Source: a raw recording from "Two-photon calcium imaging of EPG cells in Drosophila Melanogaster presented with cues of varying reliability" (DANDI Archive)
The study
The authors image EPG (head-direction, or compass) neurons in head-fixed Drosophila walking on an air-supported ball, with a visual stripe and/or wind as direction cues, and ask how cue reliability shapes the head-direction signal and how cues are combined and learned.

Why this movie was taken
It is one recording of many in that collection, not chosen for its content. Adult female, fly 68, 60D05/GCaMP7f; brighter means more calcium, a proxy for activity. A bright stripe rotates around the fly in open loop, independent of its turns; its speed, direction and position are not in the file. EPG axons are imaged by two-photon in the protocerebral bridge, which runs across the frame; each half maps the full circle of directions. Top: fluorescence. Bottom: the same view, rise above each pixel's 20th percentile in this clip; leftover brain movement also shows there. 0 to 29.88 s, 138 frames, about 0.22 s apart. Each frame averages 2 volumes and all 12 planes, so depth is lost. Rotated 90 degrees, smoothed, rigid in-plane motion correction; possibly mirrored; bleaching uncorrected; scale not recorded. The fly's turning was logged separately and is not visible.

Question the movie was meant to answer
Where in the bridge is EPG activity, and does its position, extent or brightness change while the stripe rotates and the fly walks?

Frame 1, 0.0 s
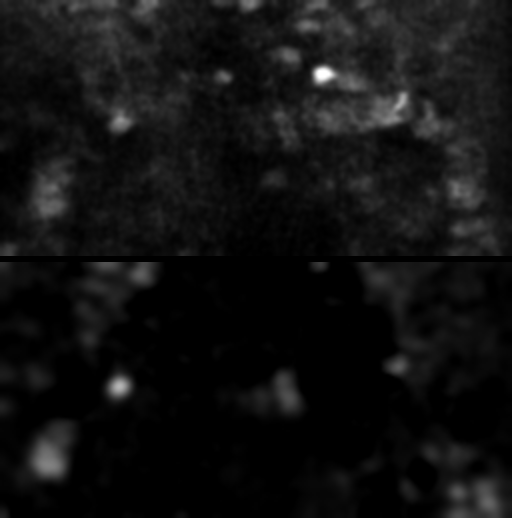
EPG neurons are the fly's compass cells. Each takes input from one wedge of the ring-shaped ellipsoid body and sends an axon to one glomerulus of the protocerebral bridge, the arch seen here. Known recurrent excitation and broad inhibition hold activity to one local bump on the ring. Because each half of the bridge maps the full circle, that bump should appear twice, with the copies about one half-bridge apart and moving in the same direction. Self-motion input, through PEN neurons, shifts the bump as the fly turns, while visual ring neurons anchor it to landmarks by plastic inhibition. Rotating the stripe independently of turning sets these inputs in conflict, testing whether the compass follows the stripe.

At the start, EPG axons are raised above their low-activity level at the outer end of one half and, more weakly, in a patch near the midline, probably at the inner edge of the other half. That spacing fits paired copies of one heading. A compact spot also rises just inward of the active end, perhaps a neighbouring glomerulus. The opposite inner arm fluoresces but shows almost no rise, so its axons are probably near baseline. One frame cannot reveal the cue's influence.

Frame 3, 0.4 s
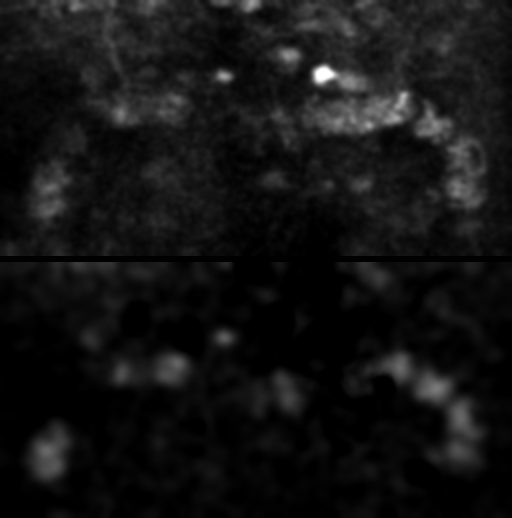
Activity in the compass network is spreading to other headings, and both halves of the bridge take part. EPG axons at the first active end and in the midline patch rise together at 0.2 s and then fall together by 0.4 s, supporting the idea that they are two copies of one heading. As they fade, axons along the opposite outer arm rise, starting faintly at its tip, while two patches rise in the first half's inner arm. These new sites also lie roughly half a bridge apart. Because each half wraps around the circle, this could be one bump broadening or shifting past the map's edge. Whether turning or the stripe drives it cannot be told, and one sample does not establish a lasting shift. Some brain movement probably contributes, since a spot above the bridge also rises.

The compact spot noted earlier vanished within one sample, faster than GCaMP7f decay readily explains, so it was probably movement rather than an active glomerulus.

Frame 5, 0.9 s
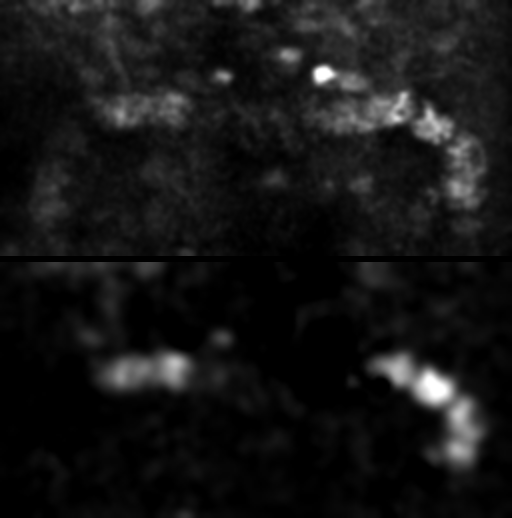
The compass has now moved its bump rather than simply broadened it. By 0.7 s EPG axons at the first active end and in the midline patch have fallen nearly to baseline, while the opposite outer arm and the first half's inner arm have brightened sharply. Both halves hold these new sites at 0.9 s, as expected of paired copies of one heading, so the shift noted earlier was not a one-sample flicker.

Old and new sites overlapped at 0.4 s, and no peak is seen crossing between them, so this looks more like a handover than a smooth sweep. Recurrent excitation probably built up the new bump while broad inhibition silenced the old one, although a fast sweep could be missed at this sampling rate.

After 0.7 s the bump's strongest point stays at the bend of the outer arm, while activity rises further toward that arm's tip, so the bump is wide. The fly's turning record, kept separately and read once per second, shows only about 33° in this first second, too little for so large a shift. The stripe is therefore the likelier cause, though its position is not known.

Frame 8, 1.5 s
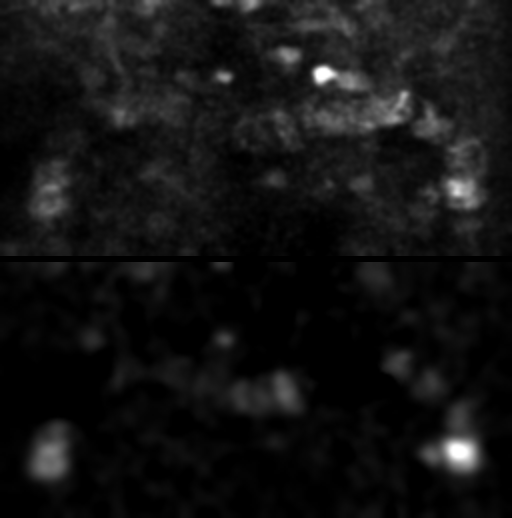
The compass bump has moved back toward its starting heading, and both copies shift the same way along the bridge. Little changes until 1.1 s. By 1.3 s, EPG axons at the bend of the outer arm and in the first half's inner arm are fading, while those at that outer arm's tip, in the midline patch and at the first active end rise together. At 1.5 s both outer ends and the midline are active, with the second outer tip strongest.

This looks like three sites but probably reports one bump: in the known EPG map, the outermost and innermost glomeruli serve neighbouring wedges, so a bump at the map's edge lights both ends and the middle. That weakens my earlier handover reading, since the old and new sites adjoin on the ring and a short, fast sweep would suffice. The bend's fading signal partly reflects slow calcium and indicator decay. The separate turning record shows the fly turning about 30° each second in one direction, which does not explain a bump that goes out and comes back, so visual input probably contributes.

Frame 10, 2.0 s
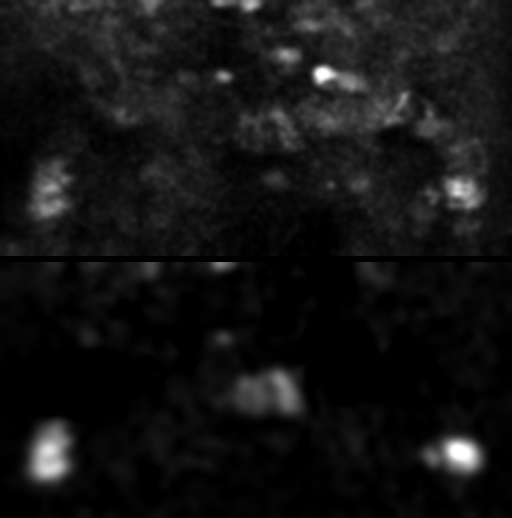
The compass bump is finishing its move to the edge of the map and sharpening there. Its trailing flank switches off in both halves: EPG axons at the bend of the second outer arm, still faintly raised at 1.5 s, are nearly silent by 1.7 s, and the weak remnant in the first half's inner arm is gone by 2.0 s. Meanwhile axons at the first outer end keep rising, the second outer tip stays strongest, and the midline patch brightens into two lobes side by side.

Those lobes are probably the innermost glomeruli of the two halves, flanking the midline. Each half would then be active at both its ends, supporting the view that these sites report one bump straddling the wrap point. Broad inhibition probably silences the trailing flank, with the indicator's decay stretching its fade. By 2.0 s the peak is moving little, so the represented heading has slowed, though the cause remains unknown.

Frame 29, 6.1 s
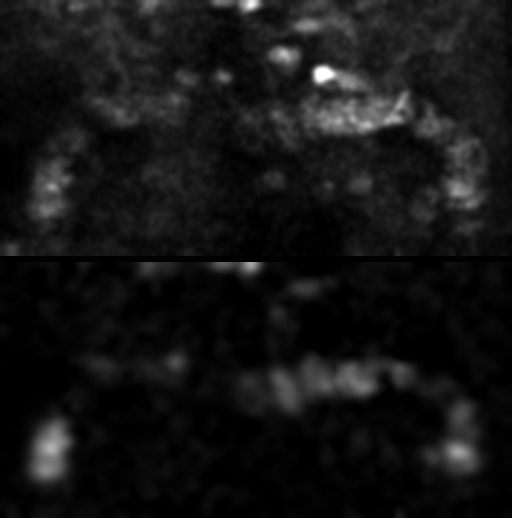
The compass bump now alternates between the map's edge and the region around the second bend, and it crosses the edge on at least part of one return. It lingers at the edge until 2.4 s. By 2.8 s EPG axons at the second bend and along its inner arm are active, and by 3.7 s the copies have retreated to the midline and the first outer end.

At 4.1 s, the first outer end and the second inner arm share weak activity. By 4.6 s the copies occupy the first half's inner arm and the opposite bend; by 5.2 s the second outer tip leads, and by 5.7 s the first outer end and midline do. The lit tip shows activity passing over the edge. Yet weak activity persists in the second inner arm at 5.2–5.4 s, so part of the bump may have retreated that way, and a full one-way lap is not established. At 6.1 s the second inner arm rises again.

At 4.1 and 6.1 s the activity is dim and wide, probably because a fast bump smears within each averaged frame and through slow indicator decay. The fly's separate turning record shows under 40° in any second here, so turning cannot carry the bump this far and the stripe probably does.

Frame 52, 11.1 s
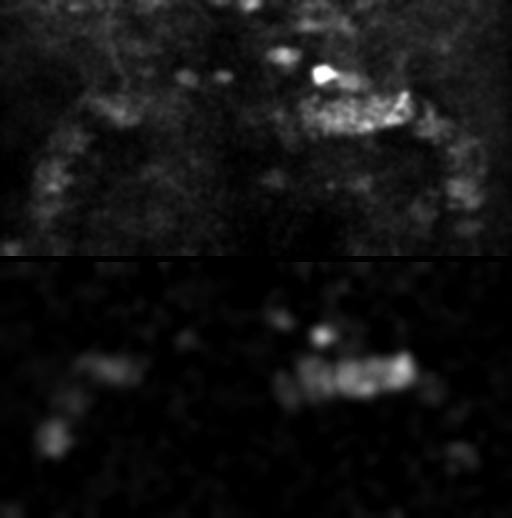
The compass now swings its bump out and back over roughly half the map instead of carrying it around the ring. From 9.2 to 9.6 s, EPG activity retreats along the second half's inner arm to the midline, while its copy leaves the first half's inner arm for the outer end. Between 10.7 and 11.1 s both copies repeat that retreat.

Between the two retreats the bump mostly goes back out the way it came. At 10.0 s the second inner arm lights before the bend, while the first outer bend and its neighbouring axons light before the middle of the first inner arm. The second outer tip stays near baseline, so no crossing of the map's edge is seen. A weaker focus also appears in the second outer arm and its counterpart in the first inner arm, with the bend still dim between, so the bump may re-form from both flanks before they merge at 10.5 s. Two swings between 6.1 and 9.2 s look much the same, each lasting about 2 s.

Axons are brightest at 10.5 to 10.7 s, while the bump lingers, probably because slow movement smears less and lets indicator signal build up. The separate turning record shows only 10–15° per second at 9–11 s, so the stripe more probably sets this rhythm.

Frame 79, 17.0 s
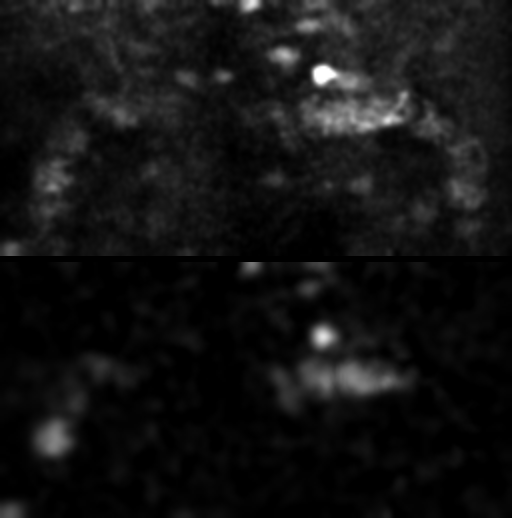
The compass bump makes another out-and-back swing, as it has about every 2 s since 11 s. At 15.0 s, EPG activity lies along the second inner arm and at the first outer end, and by 15.3 s it gathers at the midline and that outer end. At 15.9 s the second inner arm brightens first, and by 16.1 s the second bend and first inner arm follow, after which both copies retreat toward the starting arrangement by 17.0 s.

The order shows the bump mostly returning along the same arm rather than travelling on past the map's edge. The second outer tip does rise faintly at 15.7 s and the outer arm at 15.9 s, but they stay weaker than the inner arm, so they look like a second, minor focus.

The swing takes about 2 s but is uneven: the bump lingers and brightens at 15.3–15.7 s and 16.1–16.6 s, moving quickly between. The ring probably holds some headings before the stripe pulls it on. A stripe that circles the fly need not carry the bump around with it if the visual map favours some headings, or if the stripe is poorly seen for part of its path. The separate turning record shows under 40° in any second here, too little to produce swings of this size.

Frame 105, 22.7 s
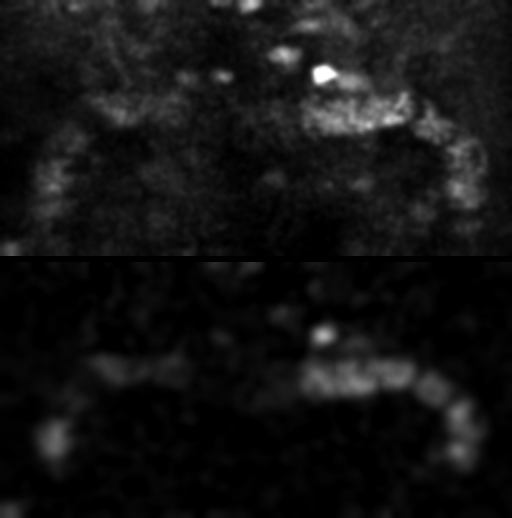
The compass repeats its swing, but this time the bump's outer flank joins in strongly. From 20.7 to 21.4 s, EPG activity retreats along the second inner arm to the midline while its copy reaches the first outer end, leaving compact patches and a faint second outer tip. At 21.8 s the second inner arm and its outer arm light together, with the bend between them dimmer, and the first half shows the matching pair of patches.

At 22.0–22.2 s the second half is active from its inner arm to the outer arm, bright and barely moving. Activity as wide as this also appeared at 12.4 and 18.3 s, so it is a recurring phase of the swing rather than a new state. The start at both flanks suggests that two nearby headings are driven at once and then merge, perhaps because visual and self-motion inputs favour different headings, or because fast motion is averaged within a sample. Route is uncertain here: the bump may have come over the map's edge, along the inner arm, or both.

By 22.7 s activity has dimmed, and the second outer arm remains raised although it was quiet at a similar phase at 17.0 s. The heading signal is therefore less focused on this retreat, though the cycle still takes about 2 s.

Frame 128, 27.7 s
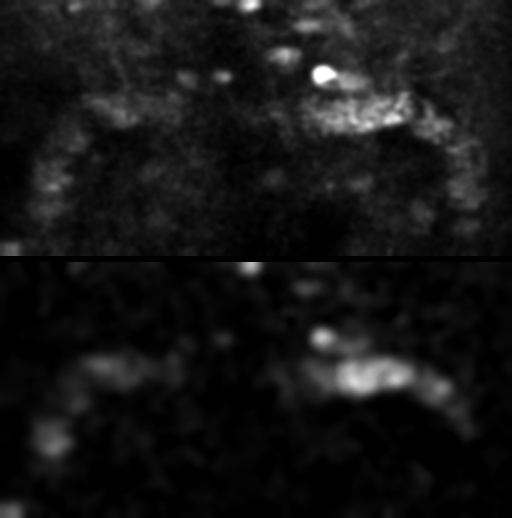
The compass continues its out-and-back swings, and the bump's width changes from swing to swing. At 24.0–24.4 s EPG axons from the second inner arm through its outer arm are all bright, as at 22 s. From 25.7 to 26.4 s, axons in the second inner arm and bend and in the first inner arm brighten together while the outer-arm flank fades, giving a narrower bump. Recurrent excitation probably strengthens the lingering bump as broad inhibition trims its edge, with indicator build-up adding brightness.

At 26.6 s the bend dims ahead of the inner arm, so the bump is retreating, and by 27.0–27.3 s it sits at the midline and first outer end. Between 27.3 and 27.7 s it travels out along the second inner arm toward the bend, while its copy moves from the first outer end into the inner arm.

The bump therefore turned around near the midline rather than passing the map's edge: the second outer tip is faint at 27.0 s and silent as the bump heads out. A return to a similar arrangement after 2 s marks one swing, not a lap. The separate turning record shows 30° or less in any second here, so turning alone cannot drive these swings.

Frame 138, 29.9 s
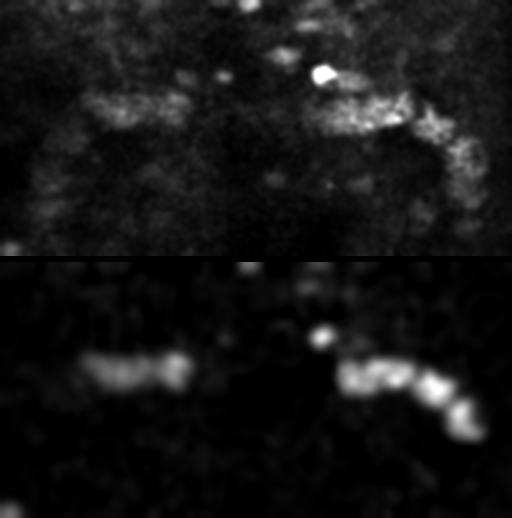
The compass completes one more swing and begins another with a wide, two-sided onset. Until 28.1 s the bump keeps travelling outward: EPG axons brighten at the second bend and along the first inner arm, while the first outer end falls silent. By 28.4 s the bend is dimming, and by 29.2 s the copies have retreated to the midline and first outer end. Both halves show this retreat, so it is a true reversal of the heading signal within about 2 s. The swing is smaller than the one before it, because the second outer arm hardly joins.

At 29.4 s the second outer arm rises just inward of its tip while the second inner arm also regains activity and the bend between stays dark. A single moving bump does not easily explain this. By 29.9 s bright activity spans the second inner arm to the outer arm, plus the first inner arm, resembling 22 and 24 s. The wide phase is therefore recurrent and can grow from both flanks. Visual and self-motion inputs favouring different headings could produce such a split start, as could fast movement averaged within one sample, but neither input is visible here.

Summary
EPG neurons encode heading as a bump of activity on the ellipsoid body ring, copied into both halves of the bridge (PMC5440168, PMC9477501). Known recurrent excitation sustains the bump, broad inhibition confines it, and turning and visual inputs shift it. Here the paired copies moved together throughout. In the first 2 s the bump went out and came back over the second outer tip, and it rested at the map's edge until 2.4 s. At 4.1–6.1 s activity crossed the edge at least in part. From about 6 s the bump mostly swung out and back over roughly half the map: along the second inner arm to the bend, then back to the midline, while its copy moved between the first outer end and first inner arm. Full laps are not established.

The swings repeated about every 1.94 s, some 15 times. Outward movement was fast, dim and often began at both flanks of the bend; the retreat was more orderly. Wide activity recurred at 5, 12.4, 18.3, 22, 24 and 29.9 s.

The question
The movie answers it largely. EPG activity is in the bridge, and its position alternates between the midline with the first outer end and the second inner arm and bend with the first inner arm. Extent changes within each cycle, from compact patches near the midline to most of the second half. Brightness peaks when the bump lingers near the bend. Peaks in part of the bend are about a fifth higher after 6 s, but neighbouring axons do not clearly share this, and a slow brightening of a spot outside the bridge suggests the focus drifted, so this is not firm evidence of stronger activity.

The stripe's position is not known, so following cannot be shown directly. The separate turning record, read once per second and ending at 27 s, never changes by more than 37° in a second and totals under one turn, so turning cannot produce these swings. In another fly of the collection that was not turning, the bridge showed a weaker rhythm of about 1.9 s. In another recording of this fly the period was about 5.8 s. Stripe rotation therefore probably paces the activity. Depth averaging and leftover movement limit precise measures of width and brightness.

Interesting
1. The 1.94 s rhythm is far more regular than the fly's turning, and a similar one appears in a second fly standing without turns. I am confident of the rhythm and fairly confident that the stripe sets it. Align bump phase with the stripe record, vary stripe speed, and repeat in darkness.

2. A stripe that circles the fly seems to move the bump back and forth rather than around. Either the visual map assigns similar headings to different stripe positions, or the cue is lost for part of its path; in a similar arena, positions directly behind the fly were treated as unseen (PMC9729112). I am fairly sure of the swings after 6 s, but not of their cause. Plot bump position against stripe position, and image with faster sampling to exclude very fast passages over the edge.

3. The bump often restarts at two flanks before merging into wide activity, clearly at 21.8 and 29.4 s. Two headings may be driven at once, but fast motion averaged over two volumes could look alike. Confidence is moderate. Examine single volumes, and compare closed loop, where visual and self-motion inputs agree.

